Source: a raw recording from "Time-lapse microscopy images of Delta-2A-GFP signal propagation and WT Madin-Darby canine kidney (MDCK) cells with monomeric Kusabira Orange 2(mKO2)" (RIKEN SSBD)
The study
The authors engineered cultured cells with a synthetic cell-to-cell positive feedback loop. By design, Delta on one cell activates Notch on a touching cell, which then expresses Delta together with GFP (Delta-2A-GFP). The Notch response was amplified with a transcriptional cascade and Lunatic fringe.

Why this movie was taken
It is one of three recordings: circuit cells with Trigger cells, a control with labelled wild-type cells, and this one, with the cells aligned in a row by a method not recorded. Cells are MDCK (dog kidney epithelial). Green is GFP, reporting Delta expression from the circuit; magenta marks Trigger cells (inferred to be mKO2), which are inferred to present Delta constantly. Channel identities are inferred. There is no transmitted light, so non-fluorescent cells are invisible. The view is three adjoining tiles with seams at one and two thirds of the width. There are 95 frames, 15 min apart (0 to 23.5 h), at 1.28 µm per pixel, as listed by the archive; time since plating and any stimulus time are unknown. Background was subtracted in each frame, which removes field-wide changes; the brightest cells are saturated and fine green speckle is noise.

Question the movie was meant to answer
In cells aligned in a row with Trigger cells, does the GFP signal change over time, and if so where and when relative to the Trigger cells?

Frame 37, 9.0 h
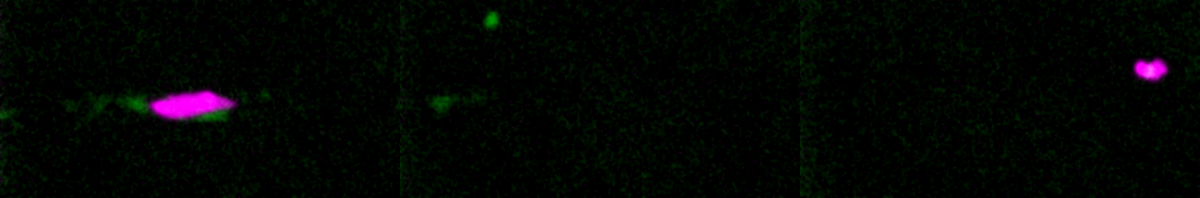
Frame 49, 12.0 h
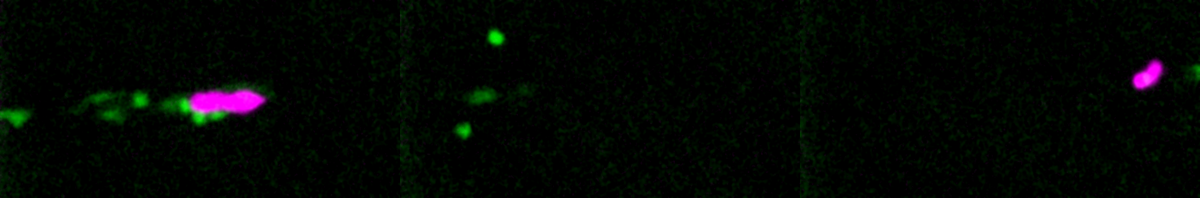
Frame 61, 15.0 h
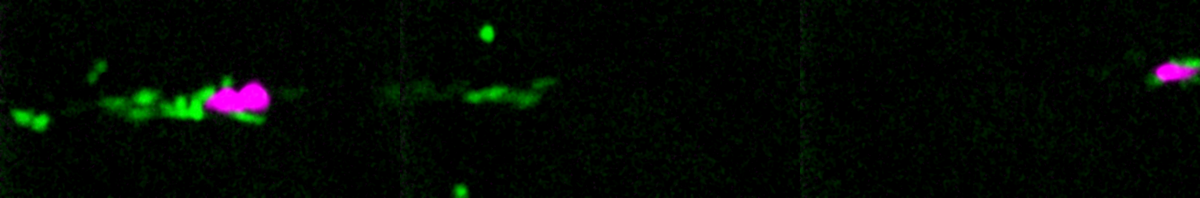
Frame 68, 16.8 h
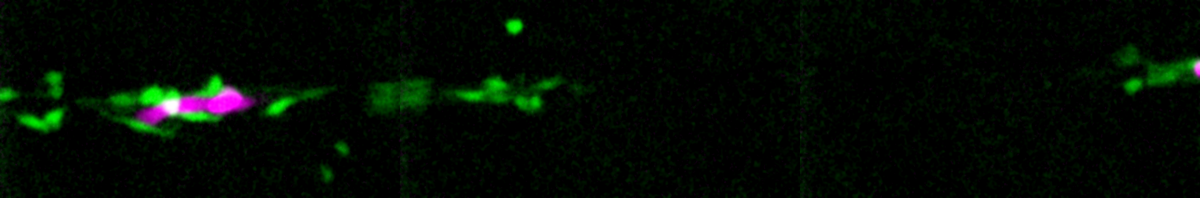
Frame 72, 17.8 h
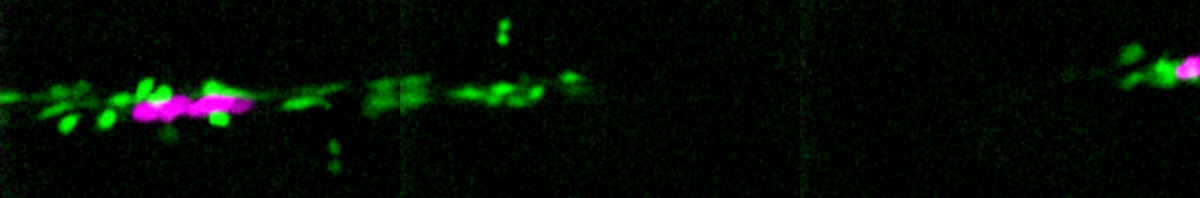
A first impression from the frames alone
The isolated group keeps growing after both of its founding cells appear to have left the row. Frames: one of the first two GFP cells leaves and is round by 8.0 h. The established in-row cell appears to leave and is round by 11.5 h. A dimmer neighbour that appeared at about 8.5 h stays, brightens and divides at 12.5 h, and further dim cells appear on both sides. Inference: activation may have been handed to neighbours and then maintained without the initiators, which is what the Delta-Notch loop is designed to do and stronger evidence than brightening beside a permanent Trigger. Cell identities around 11 to 11.5 h are not certain, and independent leak in each cell is possible.

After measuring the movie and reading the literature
Glow spreads after its first two cells leave
In one row of engineered dog kidney cells, a small glowing patch away from the visible trigger cells kept brightening and spreading after its first two glowing cells dropped out, but the movie cannot show whether its neighbours kept themselves going or were still responding to an earlier signal.

In this circuit a cell that receives Delta makes Delta and GFP, so a lit patch should be able to outlive the cell that started it. One isolated group offers a natural test, because both of its first two cells drop out. The test is weak: nobody removed a cell at a chosen time, contact and unlabelled cells are invisible, and there is one group in one movie.

The observation holds. Two GFP cells appear at 5.5-6 h, well to the right of the left Trigger group. The upper one is round and off the row by 8.0 h; the in-row one leaves between 11.25 and 11.5 h. The first reader doubted identities there. Integrated GFP largely settles it: the founder carries 23-29k and its neighbour 18-19k just before, the departed cell 24-25k and the remaining cell 19k just after, with the total conserved.

The neighbour shows no consistent slowing when the founder goes and divides at 12.25-12.5 h. A right-hand cell and then left-hand signal appear. The central strip rises about threefold from 11.75 to 15.25 h, after which the dark gap to the Trigger group closes. The left extension is partly a double image from overlapping tiles.

The departed cells give mixed evidence. The second founder stops gaining GFP on leaving (0.17-0.20 to 0.016 per hour), as contact-dependent maintenance predicts. The first does not: it gains for another 4.5-5 h, at first as fast as before. A committed cell can therefore coast, and the neighbour's smooth rise may be coasting too. Across the field, 3 of 5 off-row tracks do not gain and 2 do, one of them probably still touching the row. Ill health or detachment could also stop synthesis.

Two more results go against a simple relay. None of the three later sites is seen touching a lit cell at onset. A separate dim focus appears near x 750-815 after about 20.75 h with dark row on both sides, so cells can light without a visible lit neighbour, whether by leak or by an unseen source.

I still prefer transfer to neighbours followed by mutual maintenance (0.5), because growth continues for nearly four hours in the clean window without founder or red label. The movie cannot show it, and what lit the founders is unknown.

Propagation is the stated subject of the record, whose paper I could not read. Foci that arise without a trigger and expand by contact relay are described for a synNotch circuit (PMC13232235). What is left as new is only the natural loss of both initiators in one group. Ablating founders at set times, with all cells labelled, would decide it.

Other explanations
1. Coasting: N and the right cell were committed before 11.5 h and rise by the delayed cascade. For: A's 4.5-5 h gain off the row; no inflection in N. Against: left signal from about 13.5 h and growth to 15.25 h need longer delays, which are possible. About 0.2 as the full account, and probably part of the first hours in any account.
2. Leaky or clonal patch: sisters with the same leak light in turn, with no transfer. For: founders light with no visible Trigger; a second isolated focus arises after frame 84. Against: until then onsets are clustered and no other isolated focus is seen in the row x 620-1000, which a clone would also give. About 0.17.
3. Unseen or departed Delta source. For: the founders light at the same time as cells beside the left Trigger, and unlabelled cells are invisible. Against: no red in the group at sampled frames. About 0.1 for continued growth; a serious candidate for what lit the founders.
4. Misidentification or processing artefact. Against: conserved signal and continuous positions. About 0.03.
For the plateau of departed cells, rounding, detachment or poor health explain it as well as loss of Notch contact.

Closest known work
Nearest opened: PMC13232235 (passages). L929 cells with a self-activating synNotch juxtacrine relay show stochastic activation that nucleates locally without an external trigger and spreads as expanding waves. Same: a focus without a visible trigger that grows, by a contact relay in that paper. Differs: synNotch, lawns, and in the passages read no natural loss of initiating cells. Left as new: only the natural departure of 2 of 2 initiators from one group, with their GFP followed afterwards.
PMC10473737: not opened, seen as a search result; Notch ligand-receptor signalling strengths.
PMC6500048 and PMC10112234: opened with word searches, no matches.
Lateral induction, in which activated cells become senders, is established knowledge.

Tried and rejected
Founder-neighbour swap: rejected by conserved signal. Labelled Trigger hidden in the group: none at sampled frames. Kink in N when B leaves: none consistent across fit, segmentation and fixed aperture. Saturation as the cause of B's plateau: rejected; slight saturation in A (up to 49 px) could flatten its plateau.
Immediate stop of GFP gain off the row as a rule: rejected. Whole-field check of off-row tracks of 8 frames or more, leaving out the halves of A and B: 5 tracks; 3 do not gain (B; the one starting at frame 83, -0.107+-0.007 /h; the one starting at frame 87, +0.012+-0.007 /h, with up to 65 saturated px) and 2 gain (A at first; the one starting at frame 70 near x 169, +0.48 /h, whose area grows to 698 px beside the row, so it is probably touching or merged). Tracks were not each traced to a departure.
My earlier statement that the row beyond is silent: narrowed, because an isolated focus arises near x 750-815 from about frame 84. Left extension as independently counted cells: downgraded, doubled by tile overlap.
Processing: the file is a smoothed 8-bit export with a surface subtracted in each frame; projection or focus handling is unknown. Empty boxes stay within -0.6 to +0.4 grey levels to frame 82, so drift does not make the growth. Smoothing and overlap could blur contact and cell counts; rounding can change collected light; 15 min sampling leaves the leaving itself unseen.

